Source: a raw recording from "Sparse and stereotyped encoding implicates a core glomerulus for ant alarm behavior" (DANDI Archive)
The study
The authors image the antennal lobe, the brain's first smell centre, in living clonal raider ants (Ooceraea biroi) by two-photon microscopy, and ask how alarm pheromones are represented across its glomeruli and how alike this is between individuals.

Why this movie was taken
It is one of many recordings with alarm pheromones, general odorants or solvent; this is a negative control, paraffin oil alone, given from 2.3 to 7.3 s. The ant is a worker 91-98 days into adulthood (clonal line B; ie1-DsRed, ObirOrco-QF2, 15xQUAS-GCaMP6s). GCaMP6s in olfactory sensory neuron axons brightens as calcium rises. Right antennal lobe; up is lateral, right is anterior, though the picture may be rotated or mirrored. Left panel: fluorescence, dim planes brightened. Right panel: largest dF/F among the planes against the first two volumes, black (0% or less) to white (+150%); falls are not shown, and movement or depth drift can cause speckle, patches or bright edges. Each frame is a maximum projection of 8 of 33 planes, 15 µm apart (35-140 µm deep), so depth is lost. Sideways shifts were cancelled per plane; bleaching was not corrected. 40 frames, 0-47.18 s, 0.83 volumes/s, 0.385 µm per pixel. Nobody chose it for its content; it may be uneventful.

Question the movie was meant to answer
Does fluorescence in the antennal lobe change when the solvent alone is given, and if so where and when?

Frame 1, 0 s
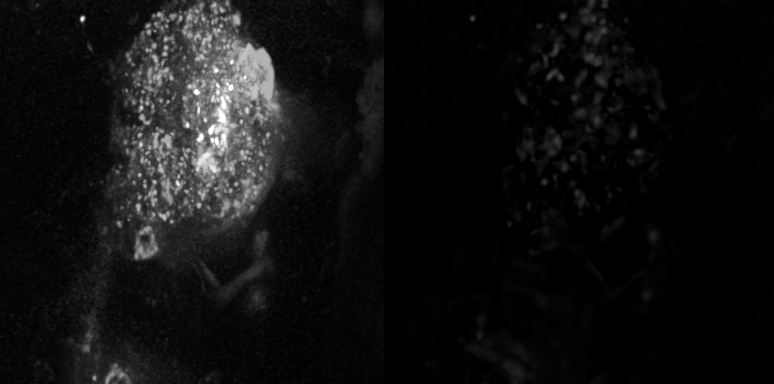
The antennal lobe is resting before any stimulus, with its sensory axons showing only basal GCaMP6s fluorescence. Olfactory sensory neurons run from the antenna into this lobe, and those carrying Orco, the co-receptor shared by insect odorant receptors, express the indicator. From other work, axons with the same receptor generally converge on one glomerulus, and clonal raider ants have roughly 500 of these [PMC11265976]. An effective odorant would depolarise particular neurons, and calcium entering their terminals would brighten the matching glomeruli within a second or so.

The dense bright grains and short strands packing the lobe are axon branches and terminals; superimposed depths blur glomerular borders. The intense mass on the anterior edge is probably bundled axons where the antennal nerve enters. Much of it sits at one fixed brightness, as expected from clipping, which could hide rises there. A small ring at the lobe's medial, slightly posterior edge may be a glomerulus with terminals around its rim, or a cell with an indicator-free nucleus.

Uneven resting brightness probably reflects axon density and expression as well as activity. The faint scattered dF/F is expected, since this volume belongs to the baseline. Paraffin oil arrives at 2.3 s. In this group's published protocol, air flows over the antennae throughout and is only redirected through the vial [PMC11265976], so the test covers solvent vapour and valve switching more than airflow onset.

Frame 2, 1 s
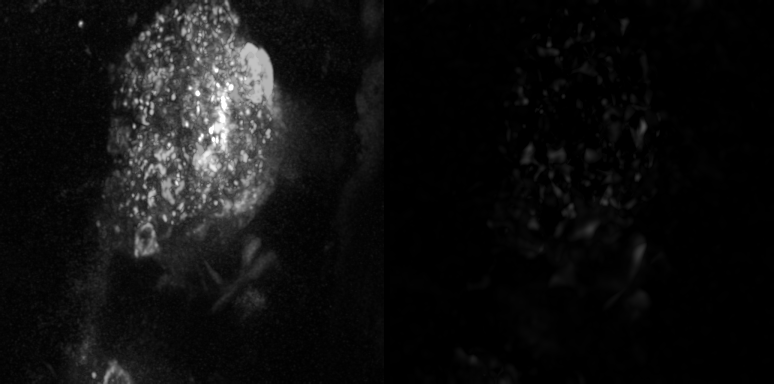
The sensory axons are still at rest: paraffin oil has not yet arrived, and no group of terminals brightens together as a glomerulus would. The faint dF/F patches have moved to other grains, with no more than weak rises. Because these two volumes together set the baseline, a spot above it in one must fall below it in the other, so this reshuffling is expected even without any calcium signal.

The brain itself probably moved slightly in depth. The arrangement of grains in the lobe differs clearly between the two volumes. The thin strands medial to the lobe change from a V to crossing, separate pieces, and the nearby ring changes outline, as though different levels of the same structures are now being sampled. Pulsing haemolymph or muscle contraction in the living ant could do this. The baseline is therefore an average of two tissue positions, and such movement sets a noise floor that any solvent response must exceed.

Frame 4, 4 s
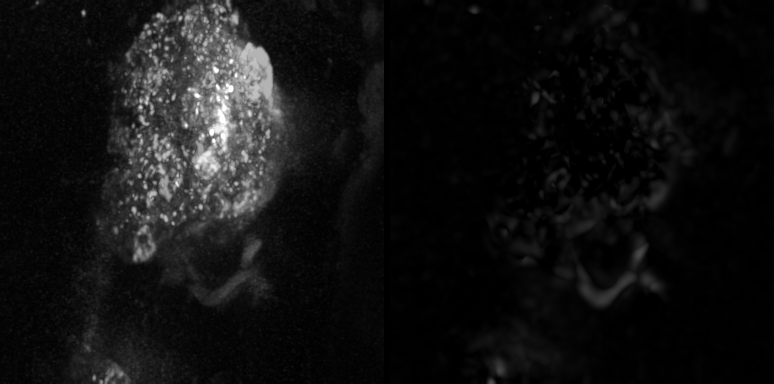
The sensory axons show no coherent glomerular response about one second into paraffin oil, but two small rises deserve watching. One compact patch in the anterior half of the lobe rose by up to about 50% as the valve opened, the lobe's strongest rise so far, yet was almost gone by the next volume with the solvent still flowing. A brief calcium rise there cannot be excluded, although such a short-lived change also fits movement. At 4 s a weaker pair of patches, about 30% above baseline at its peak, appears in the posterior-lateral lobe beside a curved axon strand. The grains there are also arranged differently from the first volume, so displacement could explain the pair.

The stronger sustained change is outside the dense terminals and is probably displacement of the tissue in depth. The medial strands join again into a thick curved V, and their dF/F rises along its whole outline. Meanwhile the ring at the medial-posterior edge narrows and its hollow centre partly fills in, and the second ring, farther medial, becomes a granular cluster. Different structures changing shape together indicates that other levels are being sampled, whereas calcium entry would brighten terminals in place. This shift was already under way before the solvent, so its timing does not implicate paraffin oil.

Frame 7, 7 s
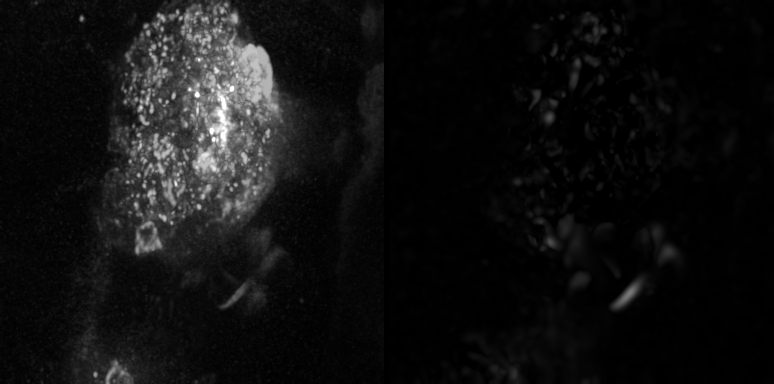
The sensory axons still show no sustained glomerular response as the five-second paraffin oil exposure ends; the 7 s volume falls almost at valve closing. Near the lobe's centre, one small round patch stands weakly above baseline at 5 and 6 s and is gone at 7 s. It was nearly as strong at 1 and 2 s and absent at 4 s, so it flickers independently of the solvent, as a bright structure passing in and out of a sampled plane would.

The posterior-lateral pair beside the curved strand persists from 4 s, and by 7 s a rounder patch joins it on its medial side. Its start shortly after solvent onset leaves a weak local response possible, but nothing comparable appears across the rest of the lobe.

The brain probably shifts abruptly in depth between 6 and 7 s. The medial V holds its shape until then and breaks within one volume into a short oblique rod and blurred pieces. In that same volume the ring on the lobe's medial-posterior edge widens, the lobe's grains rearrange, and its anterior-medial margin dims. The strands were also in separate pieces at 1 s, which favours intermittent movement over steady drift. The rod's dF/F, the strongest now, is therefore better explained by displacement than by axon firing.

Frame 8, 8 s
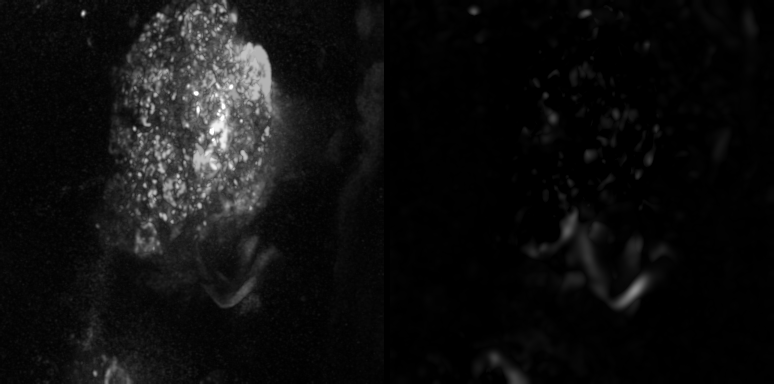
The sensory axons still show no clear glomerular response about a second after the paraffin oil stops, so neither the solvent nor its offset has produced a convincing calcium signal. The small central patch returns weakly after valve closing, again out of step with the solvent. The posterior-lateral pair beside the curved strand largely disappears, leaving only its rounder medial neighbour. Near the lobe's centre, the bright axon strand broadens and the clump just medial to it becomes smoother and flatter, which suggests that other terminals are being sampled.

The resting fluorescence of the whole lobe drops by about 9% in this one volume. Dim tissue outside the lobe falls by a similar amount, so light is probably lost as the tissue moves, rather than calcium falling in the axons.

The brain has probably shifted again rather than settled back. The medial pieces rejoin into a continuous V, with the strongest dF/F following its outline, and an arc appears at the second ring. But the medial-posterior ring keeps the displaced outline it took at 7 s while blurring and dimming, and the lobe's grains match none of the earlier volumes closely.

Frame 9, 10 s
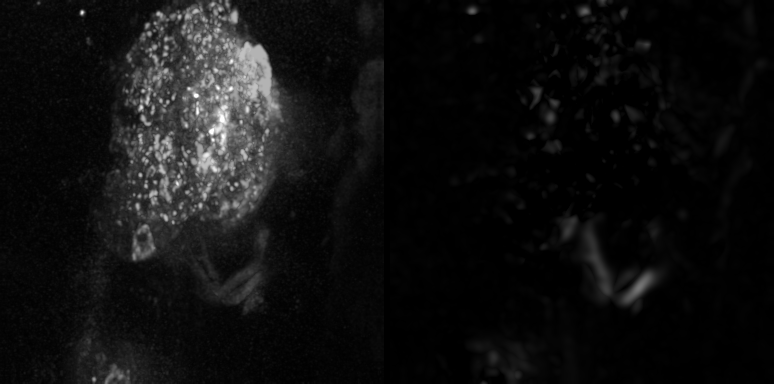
The sensory axons still show no coherent glomerular response about 2.5 s after the paraffin oil stopped, giving no sign of a delayed or offset calcium signal. Weak dF/F patches are somewhat more numerous in the lateral half of the lobe. Among them, the posterior-lateral pair beside the curved strand reappears after its one-volume loss at 8 s. Nearby terminals change shape as it does so: the central bright strand thins and the clump medial to it shrinks and breaks up. Different axon branches entering the sampled planes would explain this better than several glomeruli firing weakly. Most of the brightness lost at 8 s returns at the lobe's lateral side.

Movement probably continues. The medial V now shows doubled arms, and its dF/F again follows its outline. The medial-posterior ring sharpens around a small dark hollow and regains the shape it had during the solvent, while the second ring dims. Olfactory sensory neuron cell bodies lie in the antenna, so the nearer ring is more likely a glomerulus than one of their somata.

The ring has thus settled while the V and the lobe's grains have not, so the tissue probably tilts or deforms rather than moving as one block.

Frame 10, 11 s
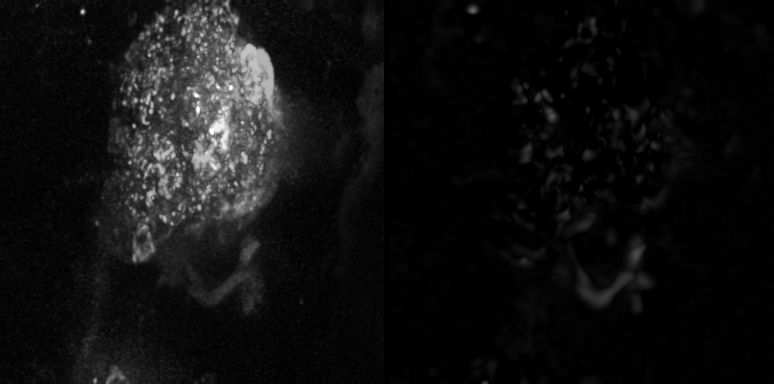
The sensory axons still show no coherent glomerular response about 3.5 s after the paraffin oil stopped. Weak dF/F now reaches more of the lobe, including its medial half, but mostly as thin arcs and slivers. A calcium rise should fill clusters of terminals in place, so these shapes fit displaced axon branches better, although weak spontaneous activity in a few terminals could be hidden among them. The posterior-lateral pair beside the curved strand persists. The central bright strand broadens again and the clump medial to it re-forms, reversing much of their change at 10 s without a matching strong dF/F patch.

Within this one volume the brain has probably returned close to the position it held during the solvent. The lobe's grains change more than in any other step so far, and now resemble those of 2 to 6 s. The medial V loses its doubled arms and becomes a single rounded bend with a forked anterior end, much as at 6 s, and the medial-posterior ring keeps its earlier shape. The V's strongest dF/F weakens and moves to the new outline. This return makes the excursion from 7 to 10 s a displacement that began and ended without a shared calcium rise.

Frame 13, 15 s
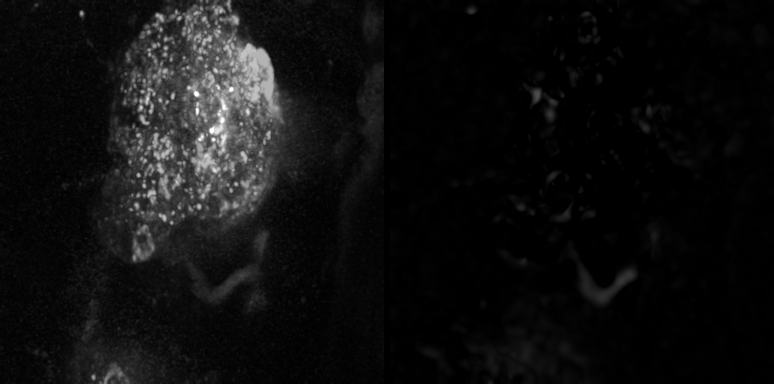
The sensory axons still show no coherent glomerular response 4 to 8 s after the paraffin oil stopped. The scattered dF/F across the lobe thins out instead of building into a delayed response. The posterior-lateral patches beside the curved axon strand persist through the interval at roughly 30 to 40% at their peaks. They have been present since 4 s, apart from the loss of most of them at 8 s. A weak local response that outlasted the solvent, spontaneous activity, or a lasting small displacement could each explain them. Their disappearance during the abrupt shift at 8 s favours displacement, and they do not spread.

The tissue probably now moves more gradually. The central bright strand breaks into beads and the clump medial to it fades, while the medial V loses its forked anterior end and its dF/F shrinks to the bend. The second ring's surroundings regain a haze with weak, grainy dF/F, reversing their dimming at 11 s. The medial-posterior ring stays hollow, so the brain is probably still tilting or deforming slightly rather than returning fully to its baseline position.

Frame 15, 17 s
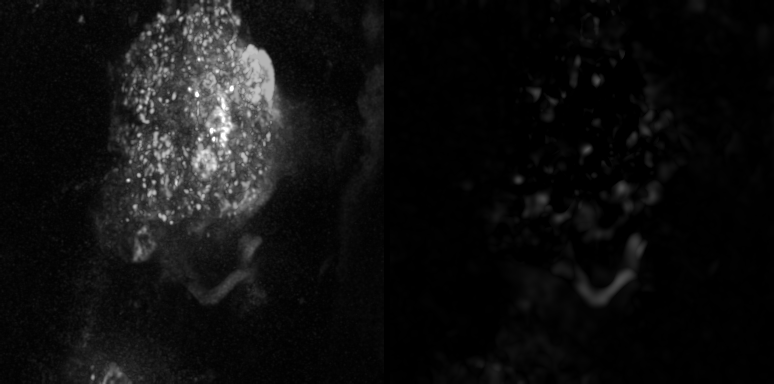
The sensory axons still show no coherent glomerular response, now about 10 s after the paraffin oil stopped, but the weak dF/F across the lobe increases again. At 16 s it is scattered over the posterior and anterior sides. By 17 s much of the posterior part fades, and several rounder patches lie along the medial margin. Their shape is more glomerulus-like than the earlier slivers, so weak spontaneous activity is possible. The clump medial to the central bright strand also gathers into a rounded, granular cluster, probably a glomerulus entering the sampled planes, since only a small spot at its edge shows clear dF/F.

Tissue movement remains the better explanation. In the same two volumes the medial V gains a thicker anterior arm, with dF/F along its new outline, while the medial-posterior ring blurs and the haze around the second ring weakens. The gradual movement suggested at 15 s therefore did not last.

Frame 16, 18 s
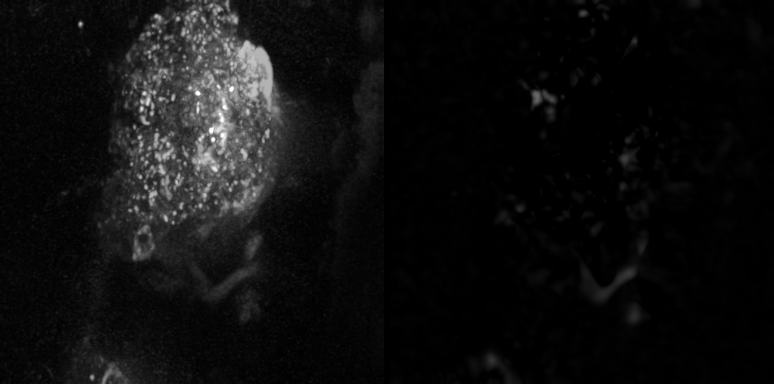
The sensory axons still show no coherent glomerular response about 11 s after the paraffin oil stopped. Most of the rounder patches along the medial margin at 17 s are lost within one volume, as the clump medial to the central bright strand flattens and breaks up. This weakens the case for spontaneous glomerular activity there, although GCaMP6s could lose much of a very weak transient in that time.

The posterior-lateral patches beside the curved axon strand, by contrast, become clearer and are now the lobe's strongest dF/F, at about 55%. They occupy the same place as the pair present in most volumes since 4 s. Several grains there brighten, which keeps spontaneous activity possible, but separate dots next to them also begin to join into a short arched strand, as expected if another level of the axons is entering the sampled planes.

The brain has probably shifted or tilted again. The medial V dims and its anterior arm thins, while a separate piece appears just medial to it with its own dF/F. The medial-posterior ring sharpens around its hollow, and dF/F appears along the second ring's rim.

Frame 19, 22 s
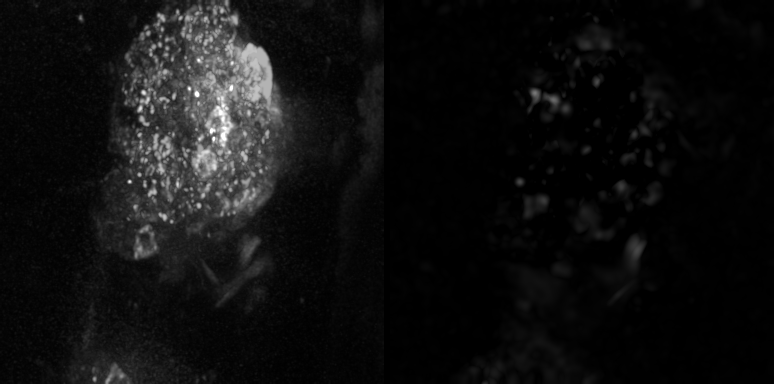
The sensory axons still show no coherent glomerular response nearly 15 s after the paraffin oil stopped. The posterior-lateral patches beside the curved axon strand are strongest at 19 s, about 70% at their peak, then weaken moderately but keep nearly the same shape and place. This steadiness makes sustained spontaneous calcium in a few terminals somewhat more plausible. A lasting local displacement remains possible, because an arched strand not seen earlier now lies under the anterior patch. The strongest phase comes some 12 s after the solvent ended.

Elsewhere, tissue probably moves again, but unevenly. The medial V stays joined through 21 s while its anterior arm lengthens, then breaks within one volume into thin oblique strands; its dF/F disappears from the bend and remains mainly on the anterior piece. Most of the lobe's terminals keep their arrangement through that step, so the break is largely local to the medial tissue. Weak, rounded patches that began to gather at 21 s are broader across the medial half of the lobe by 22 s, as the clump medial to the central strand becomes a ring-like cluster. Glomeruli entering the sampled planes would explain these patches better than many firing together.

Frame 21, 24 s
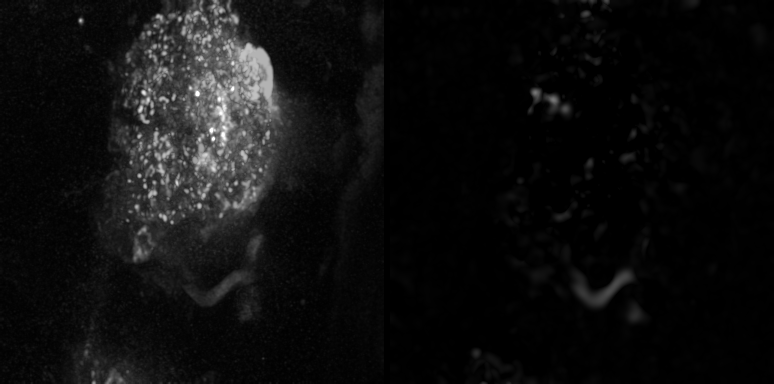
The sensory axons still show no coherent glomerular response about 16 s after the paraffin oil stopped. The broad rounded patches across the medial half of the lobe break into small grains within one volume and are sparse by 24 s, while the ring-like clump medial to the central strand flattens. Losing them together as the structures change fits glomeruli leaving the sampled planes better than many calcium signals ending at once.

The brain has probably shifted in depth again. The medial V's oblique strands rejoin at 23 s and form a smooth, thicker bend by 24 s; its dF/F moves from the anterior piece to the bend, and the medial-posterior ring narrows.

The posterior-lateral patches beside the curved strand keep nearly the same place and strength through this shift. That modestly favours sustained spontaneous calcium in a few terminals, although tissue there may simply move less and remain displaced from baseline. Just anterior to them, a round spot strengthens sharply at 23 s, where a compact new grain appears, and weakens by 24 s as the scattered dF/F thins. Its coming and going with the rest of the lobe fits a grain moving through a sampled plane.

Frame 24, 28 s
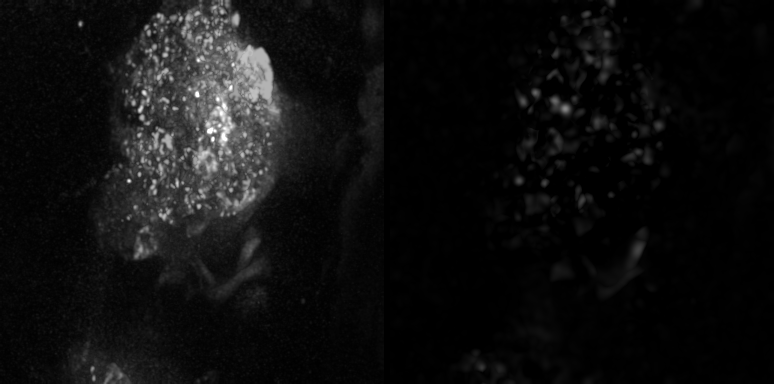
The sensory axons still show no coherent glomerular response about 20 s after the paraffin oil stopped. Weak dF/F returns across the lobe: broad, pale patches appear near its medial side at 25 s, then smaller spots and arcs spread through most of it by 27 and 28 s. The clump medial to the central strand becomes ring-like again at 25 s, as it did with the similar patches at 22 s, so the same glomeruli are probably re-entering the sampled planes. The lobe's grains lie farther from their baseline arrangement at 27 and 28 s than before, as expected if displacement produces the scattered signal.

The medial V lengthens its anterior arm at 25 s, regains its smooth bend at 27 s, then splits into oblique strands at 28 s, its dF/F shifting mainly to the anterior arm. The terminals hardly rearrange in that last step, so the V can move without the lobe following.

The posterior-lateral pair beside the curved strand weakens but stays in place. The round spot just anterior to it becomes the lobe's strongest signal, rising in step with the scattered dF/F, which favours displacement there over sustained calcium.

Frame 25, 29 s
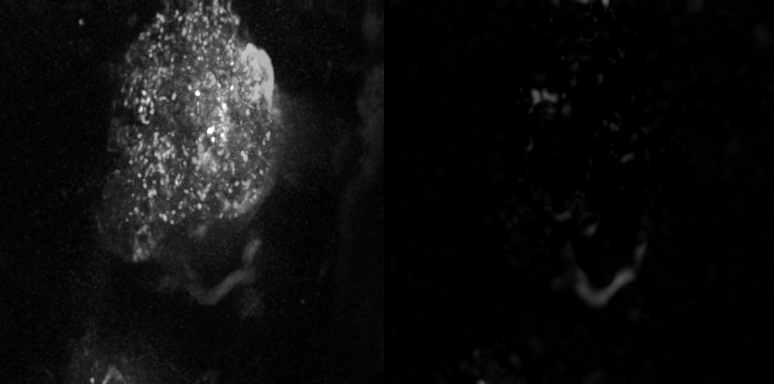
The sensory axons still show no coherent glomerular response about 22 s after the paraffin oil stopped. The weak dF/F scattered across the lobe at 28 s largely disappears within one volume. A few faint transients could fade that quickly, but the lobe's grains return nearer to their baseline arrangement in the same volume, so displaced axon branches coming back explain so many small patches vanishing together.

The brain has probably shifted or tilted again. The medial V's oblique strands rejoin into one smooth bend, and its dF/F moves from the anterior arm to the whole outline, now strongest at the bend. The medial-posterior ring opens around a darker hollow, while the central bright strand shortens.

The two posterior-lateral sites now behave differently. The round spot anterior to the pair fades with the scattered dF/F, as a displaced grain should. The older pair beside the curved strand survives and stands out again, its posterior member brightening, although its outline becomes more angular. Sustained activity in those few terminals therefore remains possible, as does a displacement peculiar to that spot.

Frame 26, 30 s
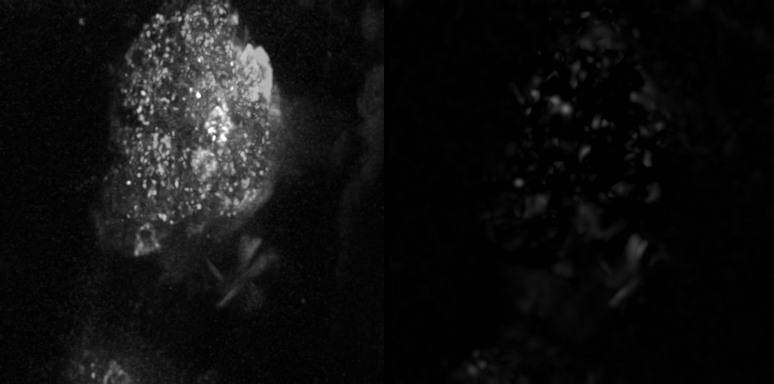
The sensory axons still show no coherent glomerular response about 23 s after the paraffin oil stopped, although weak dF/F again spreads across the lobe in one volume. It forms small spots and slivers, with hazier patches near the medial side, while the clump medial to the central strand becomes rounded and ring-like and the central strand widens into a beaded cluster.

The brain has probably shifted back to a position it occupied before. The medial V splits into oblique strands, its dF/F leaving the bend for these pieces, and the medial-posterior ring becomes a sharper, angular outline. The lobe's grains now resemble those at 22 s more than those one volume earlier, and a split V and ring-like clump were present then too. Recurring tissue displacement explains this better than renewed axon firing, though weak spontaneous activity could be hidden within it.

Beside the curved strand, the older pair weakens at its posterior end, and the round spot anterior to it returns together with the scattered dF/F. That spot therefore follows the tissue's position; the pair does so less clearly.

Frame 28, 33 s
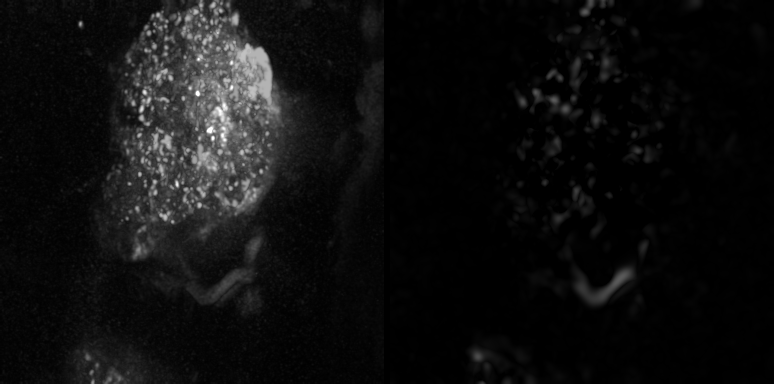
The sensory axons still show no coherent glomerular response about 25 s after the paraffin oil stopped. Weak dF/F strengthens through the lobe at 31 s, then declines and is redistributed by 33 s: the hazier medial patches and a small round posterior spot are lost, while spots at the lobe's lateral tip appear at 31 s and remain. The clump medial to the central strand stays ring-like at 31 s, then shrinks as those patches go, and the lobe's grains are farthest from their baseline arrangement when the dF/F is greatest, so displaced glomeruli still explain it best.

The brain probably deforms in two steps. The medial V rejoins by 31 s, then its anterior arm thins and its dF/F concentrates at the bend, while the medial-posterior ring narrows and fills in. Widespread lobe dF/F alongside a joined V breaks the pairing used at 30 s, so V shape alone does not predict the lobe's signal.

The round posterior-lateral spot strengthens and weakens with the rest of the lobe's dF/F, as a displaced grain would. The pair beside the curved strand keeps its place at lower strength and gives no further support for sustained calcium.

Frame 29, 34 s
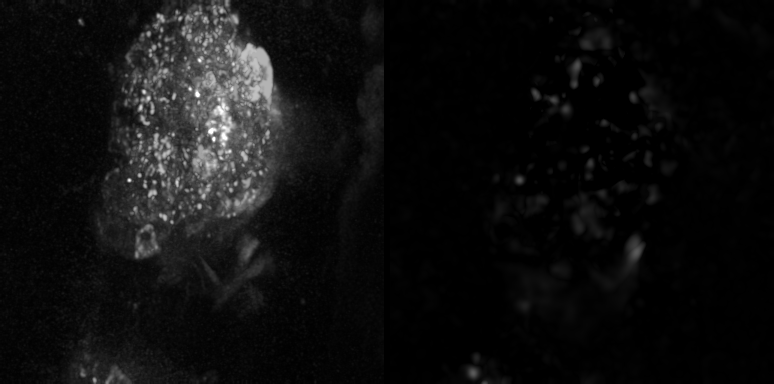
The sensory axons still show no coherent glomerular response about 27 s after the paraffin oil stopped. Weak dF/F thins over the central and posterior lobe and gathers into a dim, broad patch near the medial margin, while most spots at the lateral tip give way to haze. The clump medial to the central strand becomes smoother, so this patch probably reflects blurred glomeruli from another depth, although weak spontaneous activity cannot be excluded.

The brain has probably shifted or tilted abruptly. Within one volume the medial V splits into oblique strands, its dF/F almost leaving the bend for the anterior piece, and the medial-posterior ring opens into a sharp angular outline around a hollow. The V, the ring and the lobe's own grains all closely match their arrangement at 22 s, and nearly as well that at 30 s, so the tissue has again come back to a position it held before.

Beside the curved strand, the round spot and the older pair both weaken, giving no further support for sustained calcium.

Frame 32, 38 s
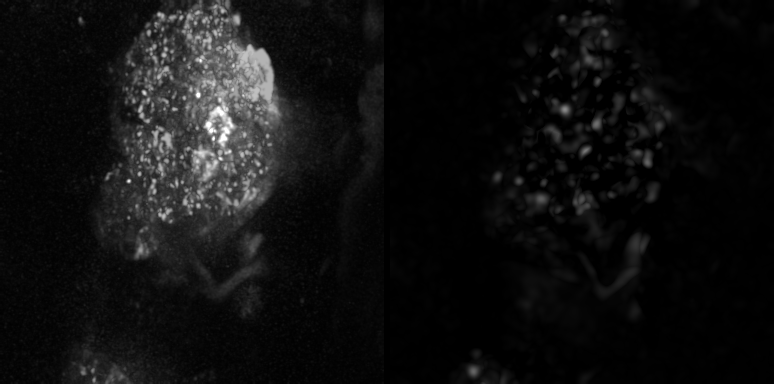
The sensory axons still show no coherent glomerular response about 30 s after the paraffin oil stopped, although weak dF/F becomes more widespread at 38 s than at any earlier time. It rises only slightly through 36 s, then roughly doubles within one volume into many spots, arcs and rounded patches. The beaded central strand opens into a ring around a darker middle in that same volume. Terminals from another level, probably a glomerulus rim, are therefore likely being sampled; in two other recordings of this ant's lobe a ring-shaped glomerulus occupies a similar place. The lobe's grains are now about as far from their baseline arrangement as at any time so far, which again links the scattered signal to displacement.

The tissue medial to the lobe keeps moving. The V rejoins at 35 s, thickens into a smooth bend with its strongest dF/F at 36 s, then thins and dims, while the medial-posterior ring's rim breaks into a lateral and a medial piece. The V looks similar at 35 and 38 s despite very different lobe dF/F, so tissue probably deforms unevenly, though weak spontaneous firing could contribute.

Anterior to the curved strand, the round spot holds its place and strengthens with the rest of the lobe. That coupling favours lasting displacement over sustained calcium.

